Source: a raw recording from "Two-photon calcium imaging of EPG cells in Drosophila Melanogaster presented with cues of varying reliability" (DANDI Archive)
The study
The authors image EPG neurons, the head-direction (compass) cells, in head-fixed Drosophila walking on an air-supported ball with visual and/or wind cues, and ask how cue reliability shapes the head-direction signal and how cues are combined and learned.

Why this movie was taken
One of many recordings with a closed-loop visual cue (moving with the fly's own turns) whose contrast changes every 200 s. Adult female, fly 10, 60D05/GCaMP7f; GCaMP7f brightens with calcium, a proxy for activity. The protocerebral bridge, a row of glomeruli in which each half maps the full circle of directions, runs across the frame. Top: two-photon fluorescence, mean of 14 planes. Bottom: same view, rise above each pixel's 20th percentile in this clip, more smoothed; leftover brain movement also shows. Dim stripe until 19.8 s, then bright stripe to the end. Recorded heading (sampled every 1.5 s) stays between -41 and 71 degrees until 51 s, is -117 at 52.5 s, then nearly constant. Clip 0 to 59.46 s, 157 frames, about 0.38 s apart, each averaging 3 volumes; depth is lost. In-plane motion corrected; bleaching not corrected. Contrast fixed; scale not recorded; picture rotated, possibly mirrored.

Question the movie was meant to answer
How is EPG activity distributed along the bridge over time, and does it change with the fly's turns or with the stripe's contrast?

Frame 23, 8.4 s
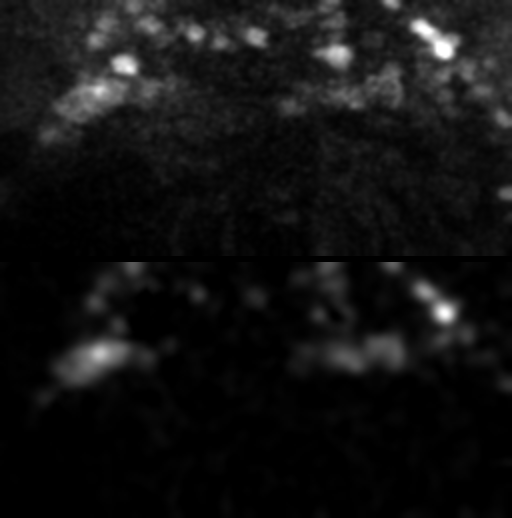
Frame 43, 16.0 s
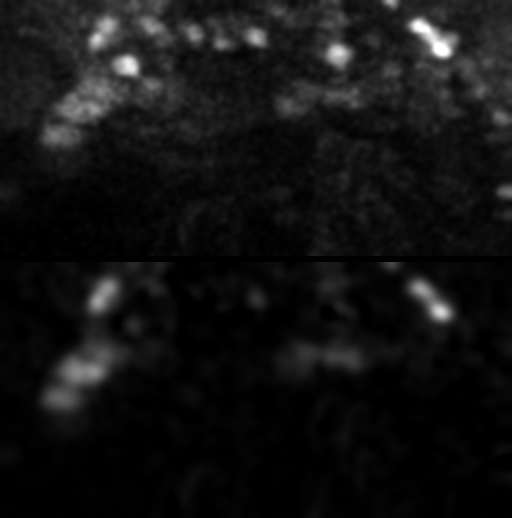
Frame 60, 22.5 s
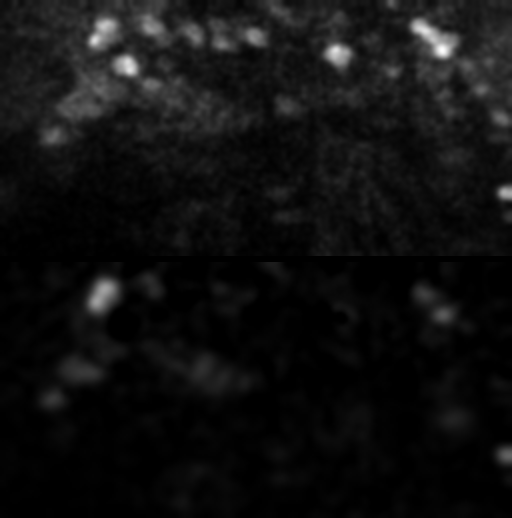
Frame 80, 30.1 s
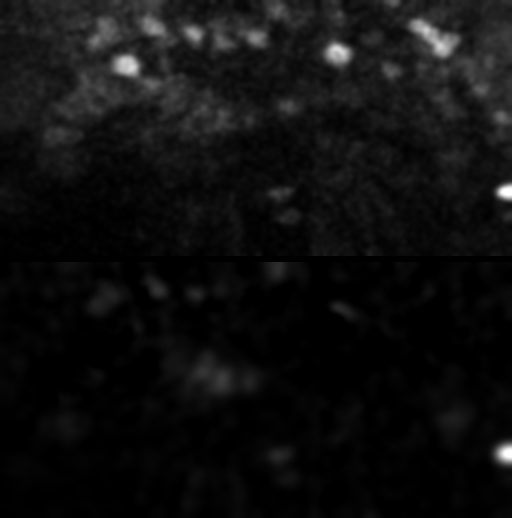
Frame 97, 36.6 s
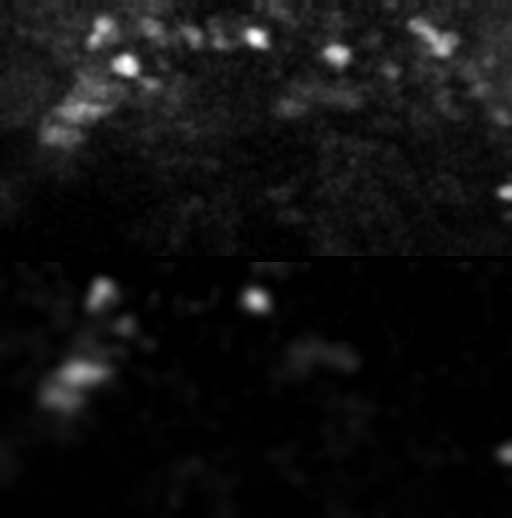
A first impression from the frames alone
The relocation after the contrast switch looks like competition between two map positions, not a simple slide. Seen: a weak inner zone appears at 21.7 s while the outer bump is still strong; both are weak at 22.5 s; the outermost glomerulus flares again at 23.6 s while the inner zone persists; only by 25.2 s is the inner zone alone. Known: ring attractors normally suppress a second bump through broad inhibition. Inference: a weakened bump may let a second position grow and compete, as models predict when strong visual input disagrees with the current phase. A single bump straddling the seam is an alternative, but the inner activity first appears toward the middle. Slow GCaMP7f decay cannot make the outermost glomerulus brighten again.

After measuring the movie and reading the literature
Two compass spots briefly overlap during a shift
In one fly, about two seconds after the stripe brightened, the compass signal faded at one place while a weaker one appeared far away, overlapping for two to three averaged frames (about one second); similar double patterns occur at other times and in other flies, so a link to the brighter stripe is not shown.

What the claim needs and lacks comes first. Showing competition between two positions needs single-volume data, imaging where ring neighbours lie together, finer headings, and repeats at other switches. None was available. Tests for specificity came out against a link to the contrast switch.

Each half of the bridge shows a ring cut open, so its innermost and outermost glomeruli are neighbours. Activity at both ends can be one bump lying across the cut.

The reader's timing holds. Until 21.3 s the bump sits on L8-L6 and R1-R3. At 21.7-22.1 s L3 and R7 rise while L7 and L6 keep most of their signal. At 22.5 s both zones are weak. Activity then stays near L1-L3 and R8 until about 32 s. The image is steady.

The route is the useful part. A bump slipping over the cut should light L1 before L3, as it does at 37-41 s and 49 s. Here L3 and R7 lead, and L1 has not started (share of final rise 0.56 and 0.85 against -0.25). Two distant positions fit frames 58-60 much better than one. This speaks for a jump with brief overlap. Against it, R8 beside the cut also rises early, generic two-bump fits are not preferred in any of frames 58-67, and the templates at 240-255 deg rest on few frames. The old zone fades more slowly than at other moves, but in essentially one interval. Each frame averages three volumes and all depths, so a jump within one frame plus calcium decay, or quick alternation, could give the same picture.

The flare at 23.6 s is in L8, R1 and the deepest ROI. The old centre, L7 and R2, stays low, so the old bump did not return. Whether the flare is the edge of one wide bump or a second position near the cut is open; the latter fits better.

The bump moved by about -105 deg against a 35 deg heading change, so the offset changed, and it later returned. Contrast had changed 1.9 s before, but the fly also turned. The same two-position test flags other times in this clip, before and after, and frames in 3 of 3 other movies; near the switch it flags 1, 0 and 0 frames there against 6 here. I therefore read this as one ordinary relocation.

The source passages read do not describe it. A fly ring model, citing earlier fly experiments, already has the new bump emerging before the old one vanishes for large shifts; mouse resets showed no secondary bumps. What remains is one possible instance without an imposed shift.

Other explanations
1. Instant jump with fading GCaMP7f at the old place, about 20%. FOR: outer activity falls steadily, frame 60 fits a faded old pattern plus a new one. AGAINST: the 58 to 59 ratio 0.84 against about 0.6 at other moves, one interval only. Not separable with 0.38 s averages.

2. One broad bump sliding through the seam, about 15%. FOR: the two ends of each half are ring neighbours; R8 rises early; one-bump phases run 48, 7, 305, 314 at frames 58-61. AGAINST: L1 lags L3/R7; a seam sweep fits worse than fading plus jump at frames 58-60 (54 v 44, 15 v 11, 20 v 4).

3. Quick sweep through the middle of the bridge during an unsampled turn, about 8%. FOR: L4 rises (z 5.1), L5 barely. AGAINST: R4-R6 stay within 1.5 SD; mid sweep 84 v 4 at frame 60.

4. Motion, projection or display artefact, about 4%: shifts at most 0.4 px, both halves and a soma agree. The mean over depth could mix other tissue into a ROI, but not create the order of onset easily.

The remaining few per cent is other causes. The 23.6 s flare is a separate question: either a wide bump across the seam or a second position near 0 deg. Two positions (0 and 255 deg) fit better at frames 62-64 (43 > 22, 39 > 24, 50 > 9), so brief competition there is not excluded; but it is not the old 45 deg position, since L7 and R2 keep low.

Cause: contrast, a turn, or spontaneous instability cannot be told apart.

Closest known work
PMC9286743 (opened, passages), nearest: fly ring-attractor model in which, for large shifts, the bump first emerges at the new place and then disappears at the old ("jump"), with smooth shifts below about 90 deg; it says similar effects were seen by Seelig and Jayaraman 2015 and Kim et al. 2017 (neither opened). SAME: order of events, large shift. DIFFERS: driven by strong imposed stimulation. LEFT AS NEW: only a possible instance without an imposed shift of position, in a closed-loop contrast change, one event.

PMC10060160 (opened, passages): mouse thalamus; low network gain accompanies faster resets, but resets passed through intermediate angles without secondary bumps. SAME: low amplitude. DIFFERS: no second bump; 90 deg cue shifts after darkness.

PMC12321575 (opened, passages): same data, block averages.

PMC9584540, PMC8865642 (abstracts only): multi-bump theory and human cue competition; loosely related.

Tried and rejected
Von Mises one- against two-bump fits did not discriminate and were not a valid negative for other movies, so I repeated the comparison with empirical templates. That strengthened the two-position reading of frames 58-60 but removed its link to the switch. A mixture of old and new patterns fits frames 60-62 (chi2/14 1.0-1.4) but not 58-59 (6.7). I had first treated the 23.6 s flare as clearly one seam-straddling bump; a check favours two positions there, so I now leave it open. The two bright-to-dark movies were not opened.

